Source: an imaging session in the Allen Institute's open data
# Strong gratings quieten most inhibitory neurons in the upper layers of one mouse's visual cortex

A stronger stimulus is usually expected to recruit more inhibition. In this patch of primary visual cortex, four out of five inhibitory neurons did the opposite. They were busy in front of an empty grey screen and grew quieter as a moving grating became stronger, and quieter again as it moved faster. Only about one cell in nine followed contrast upward.

The quietening had a memory. In the resting mouse, a slow grating kept the cells down after it had vanished, while a fast grating pushed them lower but let go at once. And when there was nothing to see, running did not raise inhibitory activity overall. It nearly silenced one set of interneurons and doubled the activity of another.

## The circuit and the experiment

Cortical inhibition comes from several families of cells. Parvalbumin (PV) cells mainly inhibit the cell bodies of excitatory neurons, and somatostatin (SST) cells mainly inhibit their dendrites. VIP cells inhibit SST cells and are inhibited by them in return. Two further families, Lamp5 and Sncg, are common near the surface. Here all inhibitory families were targeted together with the calcium indicator jGCaMP8s, so the recording shows how they divide the work but cannot name any cell's type. Excitatory neurons were invisible.

The recording follows 511 interneurons in a column 400 µm wide, at eight depths from 38 to 318 µm, roughly layer 1 to the bottom of layer 2/3. Each depth was imaged about 11 times a second for an hour. Activity is given as ΔF/F, the fractional rise in a cell's fluorescence over its baseline.

The mouse, a six-month-old male, belonged to a study of learning, but in this session it only watched. It saw 1,094 gratings drifting in eight directions, each for 2 s with a 1 s gap. In one kind of block, contrast varied from 5% to 80% at a drift rate of one cycle per second (1 Hz). In the other, drift rate varied from 1 to 15 Hz at 80% contrast. Both blocks were shown twice, with six minutes of grey screen at half time. The mouse ran for about a third of the time, typically at over 50 cm/s. The logged stimulus times ran 20 s early, so each grating's timing and identity were reconstructed and checked against the responses.

## 1. Most interneurons fall as contrast rises

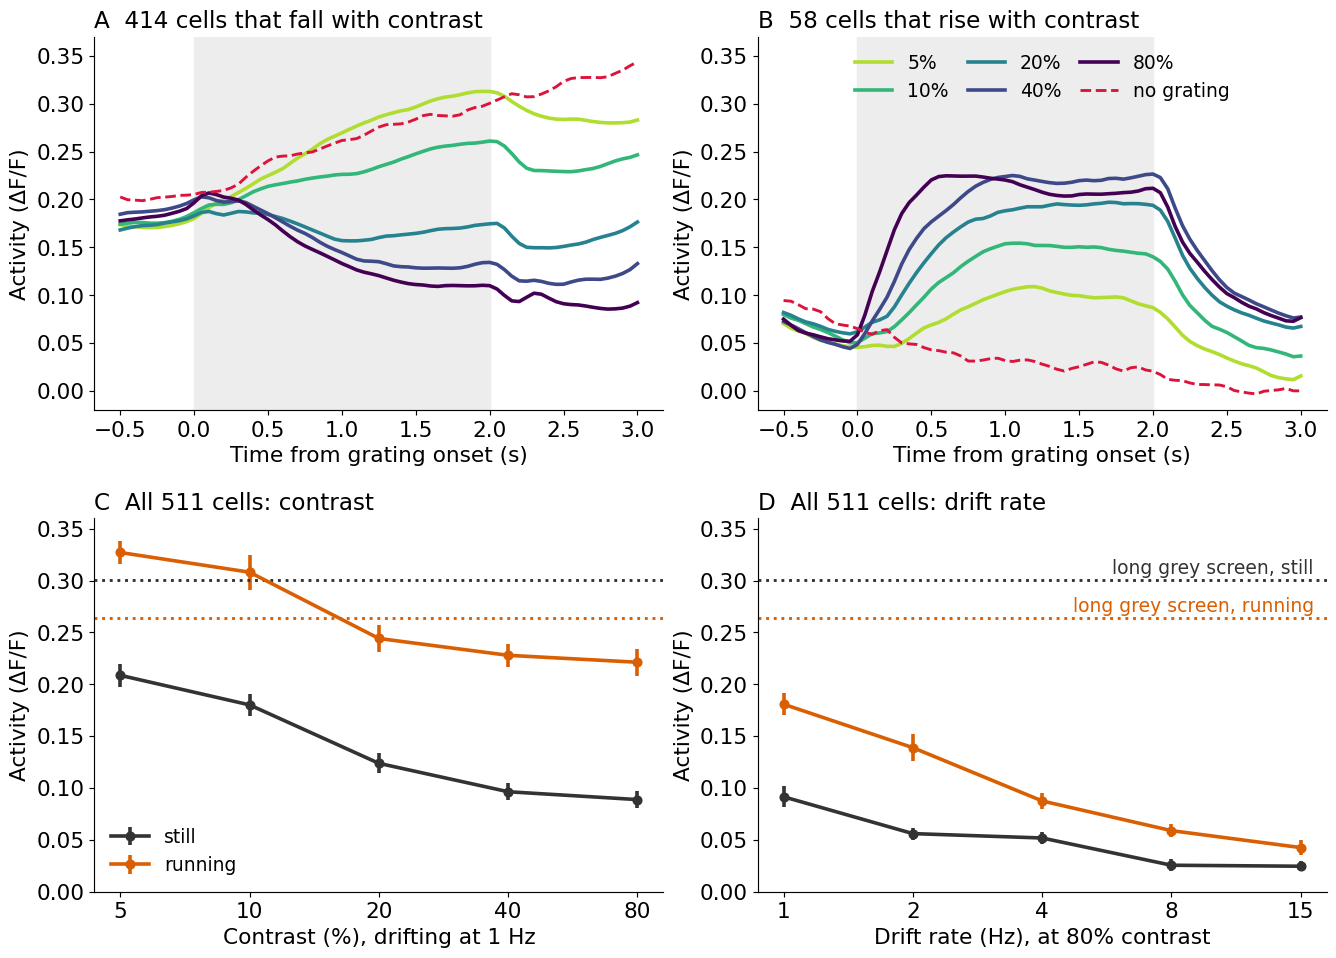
Activity fell significantly with contrast in 414 cells (81%) and rose in 58 (11%; panels A and B). Falling cells were the majority at every depth, from 69% to 89%. Cells kept their behaviour through the session: their contrast dependence in the two halves correlated at 0.90. In the still mouse, the population averaged 0.30 ΔF/F on the long grey screen, 0.21 during 5% gratings and 0.09 during 80% gratings (panel C; error bars are standard errors across trials). The steepest step came between 10% and 20% contrast.

The rise at 5% contrast in panel A looks like a response to a faint stimulus, but most of it is recovery from earlier gratings. On the 14 occasions in these blocks when no grating appeared, the same cells climbed almost identically. Some did seem to be excited: by a noisy count, 118 of the 414 exceeded the no-grating level at 5% contrast. At 80%, only 6 exceeded it and 253 were clearly below it.

Behaviour does not explain the fall. Contrast did not change running speed, and activity declined with contrast in both still and running trials. Running did lift the whole curve. Slow, strong gratings held three-quarters of all cells below their grey-screen level at rest, but only about 40% during running, when as many were above it. Nor is the fall just a dimming of the neuropil, the mesh of labelled fibres around the cells. It remained in 379 cells when all of that signal was subtracted, and it was about as common in bright tissue as in the dim regions shadowed by blood vessels.

Other work makes a part of this expected. VIP cells prefer low contrast and are suppressed by high contrast, while SST cells do the reverse (Millman et al., 2020, eLife). In a survey of identified types, gratings suppressed Sncg cells and some Lamp5 and VIP cells, but almost always excited the PV and SST cells that responded (Bugeon et al., 2022, Nature). VIP and Sncg cells are too few to make up 81% of interneurons, so the suppression here probably crosses family lines.

One candidate mechanism is the withdrawal of shared excitation. When a stimulus extends into a neuron's surround, both the excitation and the inhibition that it receives decrease, as expected of a network stabilised by feedback inhibition (reviewed and modelled by Obeid and Miller, 2025, eNeuro). A few strongly driven interneurons could quieten the excitatory cells, and most other interneurons would then lose their input. This is a guess, since excitatory activity was not seen.

## 2. A minority is driven, and few cells prefer fast motion

The 58 rising cells were close to baseline on the grey screen, at 0.00 ΔF/F in the still mouse against 0.36 for the falling cells. They reached half of their response about 0.2 s after a strong grating appeared and about 0.6 s after a faint one. The falling cells took about 0.8 s to lose half of what they would lose, although the indicator's slow decay adds to that figure. Running nearly tripled the rising cells' activity during strong gratings, from 0.13 to 0.34, yet barely moved them on the grey screen. They made up 18% of cells below 200 µm and 7% above.

This profile resembles SST cells, which favour large, high-contrast stimuli and whose responses to them grow with running (Dipoppa et al., 2018, Neuron). They are the obvious candidates for suppressing the rest.

Fast gratings argue against the simplest form of that idea. Activity declined with drift rate in 408 of all 511 cells, and at 15 Hz the population averaged only 0.03 ΔF/F in the still mouse and 0.04 in the running mouse (panel D). The decliners included 43 of the 58 rising cells. The deepest suppression therefore came when most of the supposed suppressors were themselves weakly active.

About 7% of cells rose with drift rate, some at every depth, and over half of these fell with contrast. Just 11 rose with both, all at 192 µm or deeper, where half of the recorded cells were. They could be the upper edge of a deeper population that shuts down the superficial layers during fast motion. Alternatively, fast gratings may simply cut the excitation that arrives from below.

## 3. Slow gratings leave a lasting suppression, and fast ones do not

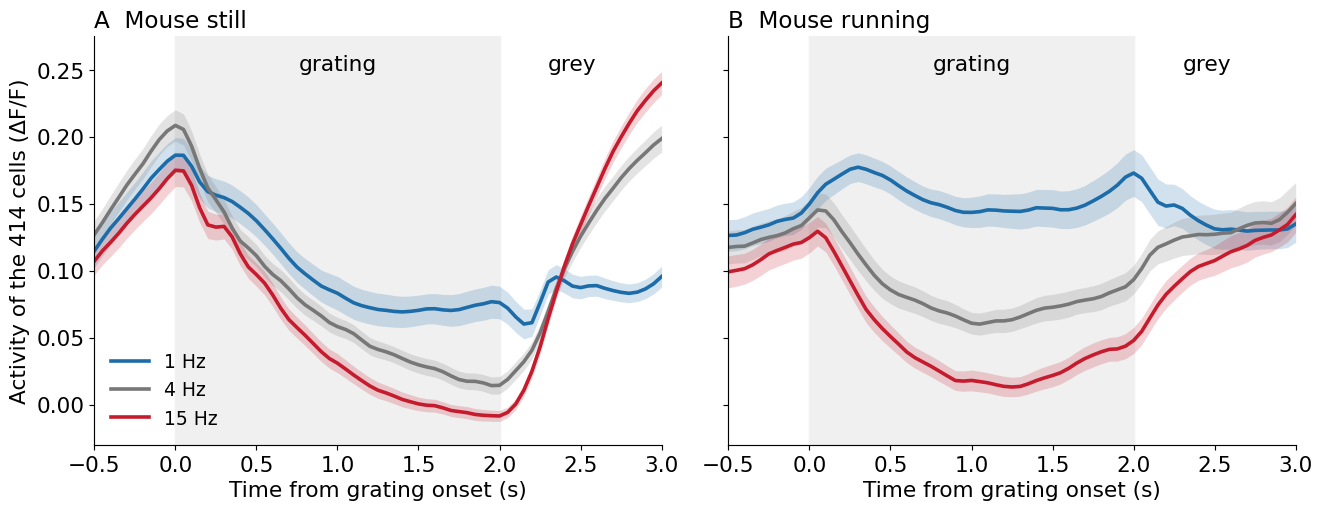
In the still mouse, the falling cells ended a 15 Hz grating at −0.01 ΔF/F and a 1 Hz grating at 0.07. Within half a second of the screen turning grey, the order had reversed. Late in the gap they had climbed to 0.21 after the fast grating but stood at only 0.09 after the slow one (panel A; bands are standard errors). Of the 414 cells, 92% were higher after the fast grating and about 80% showed the full reversal. The effect was graded across the five drift rates, appeared in both halves of the session, and remained when the wheel stayed motionless through the gap.

A sluggish indicator cannot produce such a crossing, because the cells that had been pushed lower overtook their own less suppressed trace. Calcium events, a closer guide to firing, were four times stronger in the gap after 15 Hz than after 1 Hz. After the slow grating they stayed at about a third of their grey-screen level, although the screen was already grey. Running greatly weakened the effect: fluorescence converged on about 0.13 whatever the drift rate had been (panel B), and events differed only 1.5-fold.

The contrast of a slow grating also left a mark on later trials. Its effect on fluorescence was still 70% as large during the next grating and 29% during the one after, and was gone by the third. Much of that long tail is probably lingering calcium, since the carry-over in calcium events was only 12% at the next grating. The firm result is a suppression that outlasts the stimulus by at least a second.

Depth and duration of suppression thus seem to have different causes. A slow grating may dwell on each part of the retina long enough to leave an afterimage, which the cortex might treat as continuing contrast, whereas a fast one averages out. Slow GABA-B inhibition or depressed excitatory synapses could also prolong the quiet. This session cannot choose among them.

## 4. On an empty screen, running exchanges one set of interneurons for another

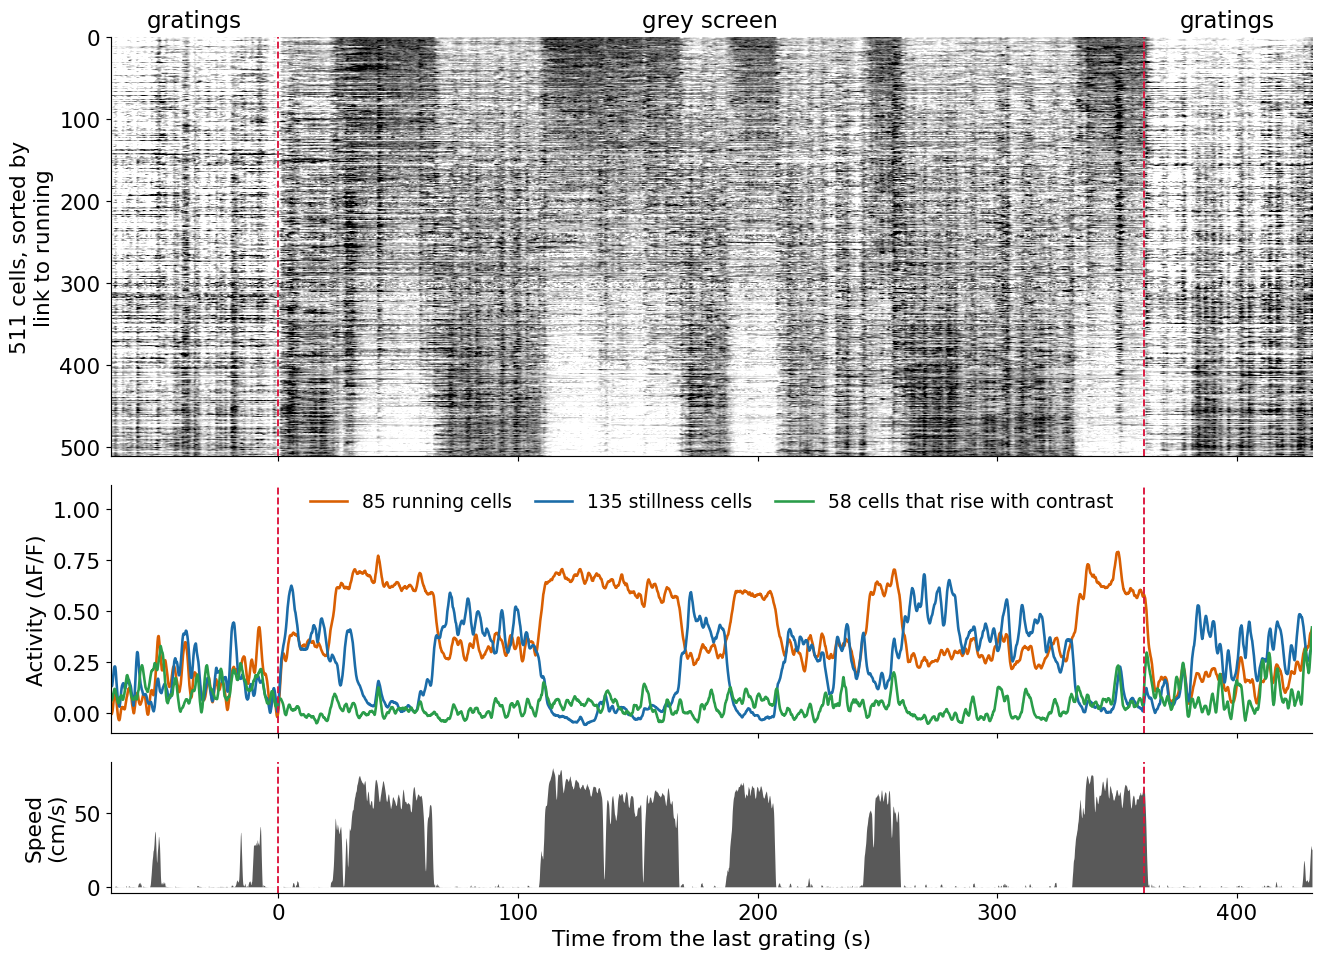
When the gratings stopped, most of the population lit up within seconds and remained active for the six minutes of grey (top panel; darker is more active). The mouse ran five times. Mean activity changed little, from 0.30 ΔF/F when still to 0.26 when running, but this concealed a large exchange. Running lowered activity in 42% of cells and raised it in 29%.

At the two ends of this continuum, where the correlation with running exceeded 0.4 in size, were 135 stillness cells and 85 running cells. Stillness cells dropped from 0.39 to 0.06 during a run, while running cells doubled from 0.30 to 0.62. Every stillness cell picked from the first half of the grey period also fell with running in the second half. They were about a third of the cells above 200 µm, 11% at 236–272 µm, and a third again at 318 µm.

Movement of the brain is an unlikely cause. Stillness cells dimmed by 8% in raw brightness while their surroundings dimmed by 1%. During fast gratings, when they were already suppressed, running dimmed them by only 1–2%.

These opponents agreed about vision: 92% of stillness cells and 81% of running cells fell with contrast. Across the population, a cell's relation to running said almost nothing about its relation to contrast (correlation 0.06). Behavioural state appears to select which interneurons are active, while the stimulus sets how active they can be.

The screen also changed the balance. During grating blocks, running raised activity in 72% of cells and lowered it in only 15%. It added about 0.11 ΔF/F to the population during slow gratings, but only 0.03 during the fastest ones. Cells largely kept their rank between the grey screen and gratings (correlation 0.73), as though a common visual boost were added to a fixed personal preference.

Running is known to affect interneurons differently with and without visual input (Pakan et al., 2016, eLife). Preference for rest or running also follows molecular subtype and the acetylcholine receptors that each subtype expresses. PV basket cells and some Lamp5 and VIP subtypes favour rest, while most VIP cells favour running (Bugeon et al., 2022). One neuromodulator acting on different receptors could therefore produce the exchange. Pupil size was not available, so running and arousal cannot be separated here.

## 5. Strong, slow gratings can set the resting network ringing

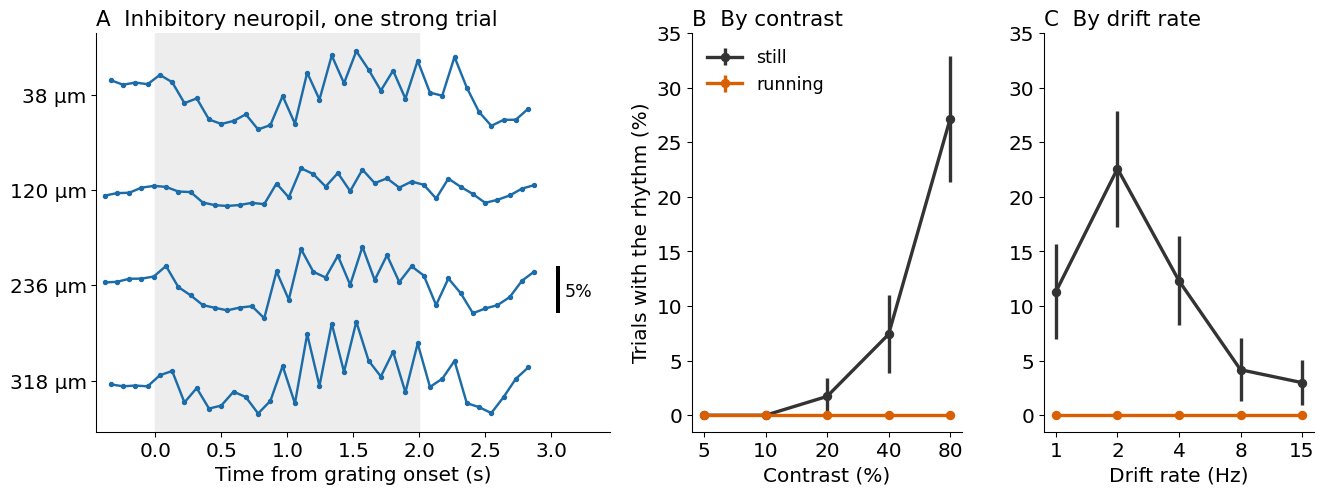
On some trials the inhibitory neuropil broke into a rhythm of about 4.4 Hz, shared from the shallowest depth to the deepest (panel A, an unusually clear example). The depths were sampled at staggered moments, which together resolve this frequency. Episodes with at least ten times the usual grey-screen power at 4–7 Hz occurred on 36 of 174 still trials with strong 1 or 2 Hz gratings (21%). They occurred on none of 124 still trials at 5–10% contrast and on none of 384 running trials (panels B and C).

The rhythm was not a copy of the stimulus. It quickened only modestly with drift rate, from 4.3 Hz with 1 Hz gratings to 4.7 at 2 Hz and about 5.3 at 8 Hz. About half of the cell bodies followed it detectably, or a fifth with all neuropil subtracted. They moved in phase, whereas a shaking brain should brighten some and dim others. The rhythm did not cause the general suppression either: the falling cells averaged 0.07 ΔF/F on strong, slow trials with or without it.

Similar visually evoked oscillations occur in the membrane potential of mouse visual cortical neurons and grow with stimulus familiarity (Gao, Lim and Chubykin, 2021, Journal of Neuroscience). Recurrent cortical connections or a loop through the thalamus are the likely generators. Those authors note that such rhythms can persist during movement. Their absence here may reflect how hard this mouse ran.

## 6. Quietened cells still carry the direction of motion

Suppression did not erase the stimulus. With strong, slow gratings, 77% of falling cells and 93% of rising cells distinguished among directions. The preferences of single cells were modest: direction accounted for a median 8% of the remaining trial-to-trial variance in falling cells and 17% in rising cells, where chance gives 2–3%.

Together, however, the cells were informative. Patterns from one half of the session identified the direction in the other half on 75% of trials at 80% contrast, where chance is 12.5%. They still managed 62% at 5% contrast, and 57% at 15 Hz, when average activity was near its floor. The falling cells alone reached 72% at high contrast.

Much of their preference was shared. With strong, slow gratings, about half of the falling cells were least suppressed by one and the same direction, in which the group averaged 0.17 ΔF/F against 0.12 for the others. That direction led in both halves of the session, at rest and during running. The rising cells' preferences were scattered. A common biased input to the falling cells could explain this, although eye movements, which went unmeasured, might contribute.

VIP cells have been reported to respond at low contrast almost solely to front-to-back motion (Millman et al., 2020). At low contrast the falling cells instead mildly favoured two opposite directions, another hint that they are a mixture of types.

## 7. The groups are intermingled and persist without a stimulus

Pairs of cells that fluctuated together on the grey screen also tended to fluctuate together across repeats of a grating. In the still mouse, the two patterns of pairwise correlation matched at 0.49. The rising cells remained a group even with nothing to see, correlating at 0.20 with one another and near zero with the stillness and running cells. Shared inputs, or the electrical synapses that commonly join interneurons of one type, could hold such groups together.

Distance mattered little. During gratings, trial-to-trial correlations within a depth declined from 0.25 for cells less than 50 µm apart to 0.20 beyond 300 µm. They declined from 0.21 between adjacent depths to 0.16 across more than 200 µm of depth. On the grey screen, coupling was weaker and more local, falling from 0.15 to 0.08 with lateral distance. Neighbours were no more alike than distant cells in their dependence on contrast or running.

The suppression also did not wear off over the hour. In the still mouse, the falling cells lost 0.12 ΔF/F between 5% and 80% contrast in the first contrast block and 0.19 in the second, about two-thirds of their activity each time. The rising cells' activity during one and the same strong grating weakened from the first block to the last, by 17% during running and 35% at rest. The focus drifted by 7–15 µm over that time, so these slow changes cannot safely be called adaptation.

## What this suggests

In this mouse, the upper layers maintained widespread inhibitory activity when there was little to see, supplied by partly different cells at rest and during running. Strong patterns turned most of it down, especially at rest, while driving a small, somewhat deeper minority. Fast patterns weakened most of those too. Whether excitatory neurons then received less inhibition is unknown. A few driven cells might outweigh hundreds of quiet ones, and calcium signals may under-report fast-spiking PV cells. The fractions come from one site in one animal, and the molecular identity of the falling majority is the main thing left to learn.

